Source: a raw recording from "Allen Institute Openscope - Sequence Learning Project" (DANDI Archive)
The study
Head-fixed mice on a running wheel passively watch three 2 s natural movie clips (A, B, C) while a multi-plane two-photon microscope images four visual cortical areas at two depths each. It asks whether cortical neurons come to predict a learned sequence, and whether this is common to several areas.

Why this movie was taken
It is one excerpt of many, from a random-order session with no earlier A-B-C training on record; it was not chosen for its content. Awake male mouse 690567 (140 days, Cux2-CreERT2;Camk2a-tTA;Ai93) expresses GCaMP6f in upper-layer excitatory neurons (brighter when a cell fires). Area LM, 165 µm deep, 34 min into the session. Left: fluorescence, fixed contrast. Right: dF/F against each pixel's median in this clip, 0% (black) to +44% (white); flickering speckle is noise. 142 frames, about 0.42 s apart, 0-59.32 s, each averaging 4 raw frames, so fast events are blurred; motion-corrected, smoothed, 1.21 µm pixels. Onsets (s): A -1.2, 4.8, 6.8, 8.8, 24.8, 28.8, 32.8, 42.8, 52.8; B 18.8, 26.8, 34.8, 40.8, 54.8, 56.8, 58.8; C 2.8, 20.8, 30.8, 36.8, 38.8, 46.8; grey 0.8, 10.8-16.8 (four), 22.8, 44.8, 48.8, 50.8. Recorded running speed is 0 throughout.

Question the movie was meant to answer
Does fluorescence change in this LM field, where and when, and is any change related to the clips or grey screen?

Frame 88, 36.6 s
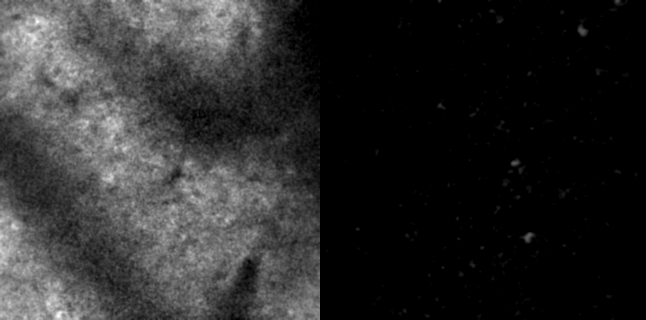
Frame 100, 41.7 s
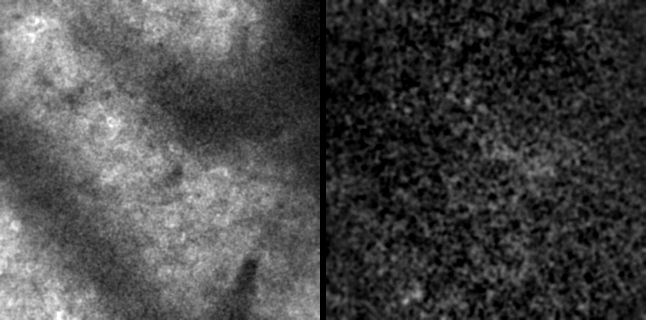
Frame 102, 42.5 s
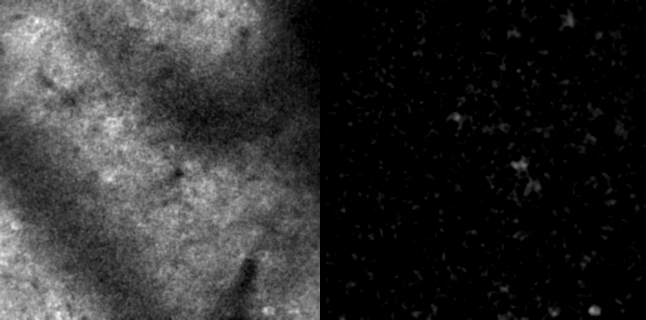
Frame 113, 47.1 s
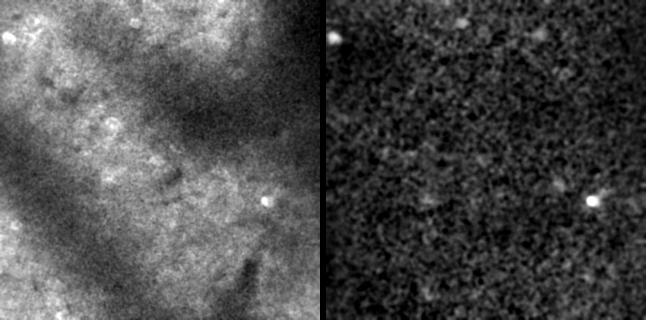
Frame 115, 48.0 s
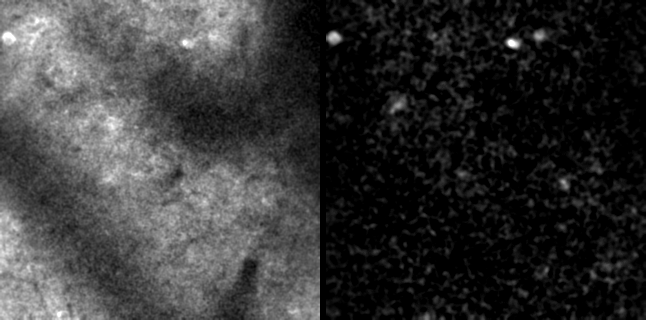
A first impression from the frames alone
A small ensemble, not just one cell, recurs at the end of clip C whatever comes next. The notes follow one late-C cell (4.6, 38.7, 40.8, 48.8 s). Comparing the 38.7 and 48.8 s frames, a dim second spot and a bottom-edge third spot are also lit, and both fall at about the same places in the two frames. These frames sit at 1.9-2.0 s into C. The screen goes to another C after the first and to grey after the second, and the main cell also fired at 4.6 s before A. Firing before or at the boundary, regardless of the next stimulus, suggests a late-C feature or elapsed time within the clip rather than the identity of what follows. The co-firing suggests shared input or recurrent coupling. The two dim partners match by eye in two frames only, and the main cell was not noted at the ends of the Cs starting at 20.8 and 30.8 s.

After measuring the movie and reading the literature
Spots in visual cortex follow one clip's end
In a mouse with no recorded training on the clip sequence, three spots in a visual area brightened near the end of clip C (clearly in 5, 3 and 6 of 6 showings) whatever came next, and two of them did so again five days later, so they probably follow something shown late in that clip and not a clock or the next picture.

What could not be tested comes first. Clip C's frames and the session's other C showings were not supplied, so the visual trigger is inferred, and the paired imaging plane was not available to rule out leakage.

The first reader saw a bright cell and two dim spots lit together at 38.7 and 48.8 s, near the end of clip C. That is real: each reaches z 4.3 or more in both frames. Over all six Cs, z exceeds 3 in 5/6 (main), 3/6 (left) and 6/6 (bottom). With positions fixed from the two named frames, the two Cs never viewed beforehand still give p of 0.045 or less for each spot. Late in A, B and grey the spots pass z=3 in 0/24, 1/24 and 1/24 presentations; the two exceptions are late in A.

Elapsed time and anticipation of the next stimulus are therefore poor accounts: the cells ignore the same moment elsewhere, and the successors were A, grey, A, C, B and grey. A response to C ending is harder to exclude. Frames average 0.42 s and it is unknown whether labels mark a frame's start or centre. Onset fits are 1.65-1.84 s for centre labels and 1.87-2.04 s for start labels, the latest being the left spot. Corrected by the V1 latency measured in another mouse, the trigger falls at about 1.6-1.8 s under either convention. A feature inside C is favoured, not proven.

'Ensemble' is only partly earned. Main and left amplitudes co-vary (r=0.96, six trials), but neither follows the bottom spot, and outside late C the three are uncorrelated. Shared visual content suffices. Late C is also not special: similar numbers of spots lock to other moments of B and C.

Five days later the field registers locally (r 0.88, 0.85, 0.66). Main responds in 9/10 Cs and bottom in 10/10, each 0/20 in late A and B; left is 0/10. Other late-C spots are present, such as (100,97). Drift, training, running and focus cannot be separated.

Processing: frame averaging blurs timing and can hide weak events, and the median baseline and excerpt limit counts to six Cs, but none of these would create brightening tied to one clip. Motion was 0.1 px or less.

The nearest paper, PMC8397750, already describes sparse, precisely timed movie episodes in V1 with gain that varies over weeks. What is left as new is LM, short clips, varied successors, and two persisting spots in one mouse.

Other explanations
1. OFF response to C ending, or to the change of stimulus. For: 0.42 s frames straddle the boundary, onsets are known to 0.1 s, and start-label fits in the main movie are 1.94-2.04 s. Against: centre-label fits and all day-145 fits are before 2.0 s; V1-relative timing puts the trigger inside C. About 14%.
2. Elapsed-time signal. Against: at most 1/24 per spot late in other stimuli. Under 2%.
3. Anticipation of the next stimulus. Against: no earlier training, random order, four kinds of successor over six Cs. Under 2%.
4. Recurrently coupled ensemble (could coexist with the best explanation). For: main-left amplitude correlation 0.96 over six Cs (exact permutation p=0.007; about 0.02 after correction for three pairs; two-frame sums 0.83). Against: main-bottom 0.13, left-bottom 0.33; outside late C r = 0.00, -0.02, 0.15; day 145 main-bottom 0.21 over 10 Cs. About 8% for all three.
5. Left spot is leakage from a paired plane or an out-of-focus process (general knowledge; paired plane not supplied). About 15%, that spot only.
6. Motion, flicker or noise: a check and the p values in a check speak against. Under 1% for main and bottom, about 3% for left.

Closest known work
Nearest: PMC8397750 (opened, passages read). Mouse V1 cells respond to repeated natural movies in brief episodes, precise in time over weeks but variable in gain, with episodes shared across neurons. Same: sparse, time-locked episodes, kept over days with changing amplitude. Different: V1, 30 s movies. Left as new: LM cells, 2 s clips in random order, with varied successors; two persisting spots in one mouse.
PMC8397766 (opened, passages read): V1 responses to natural movies drift over sessions. Same: responses change over days. Different: V1, no clip-order manipulation.
PMC10619982 (opened, passages read): most LGN, V1 and AM-PM neurons have movie-fields, also in immobile mice. Different: another movie, other areas.
PMC10849505 (abstract only): V1 sequence learning raises activity at the time of an omitted stimulus. Different: trained animals.

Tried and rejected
- Three-spot ensemble by trial correlation: only main-left is strong, n=6.
- My first wording that four Cs played no part in choosing the spots was too strong: frames 12 and 98 had been viewed. Redone with positions from frames 93 and 117 only, and with the two Cs never viewed.
- A single-frame control at 1.95 s (0/23) missed two late-A events; widened to 1.5-2.25 s.
- A check counts used z clipped at 8 and counted plateaus repeatedly (58 at day 145); recounted without clipping as 5.
- Circular shifts: the true alignment ranks 1 of 142 for all three spots in the main movie. At day 145 main ranks 2, bottom 1, left 43.
- Label convention: only V1 gave a usable step and start, centre and end labels fit equally (SSE 13.3 each). AM, PM and LM fits were too weak.
- Left partner at day 145: a search within about 16 px found mean z of 0.3 at most.
- Main, (156,302) and (100,97) weaken in the last day-145 Cs, as running stops; time and running are confounded.

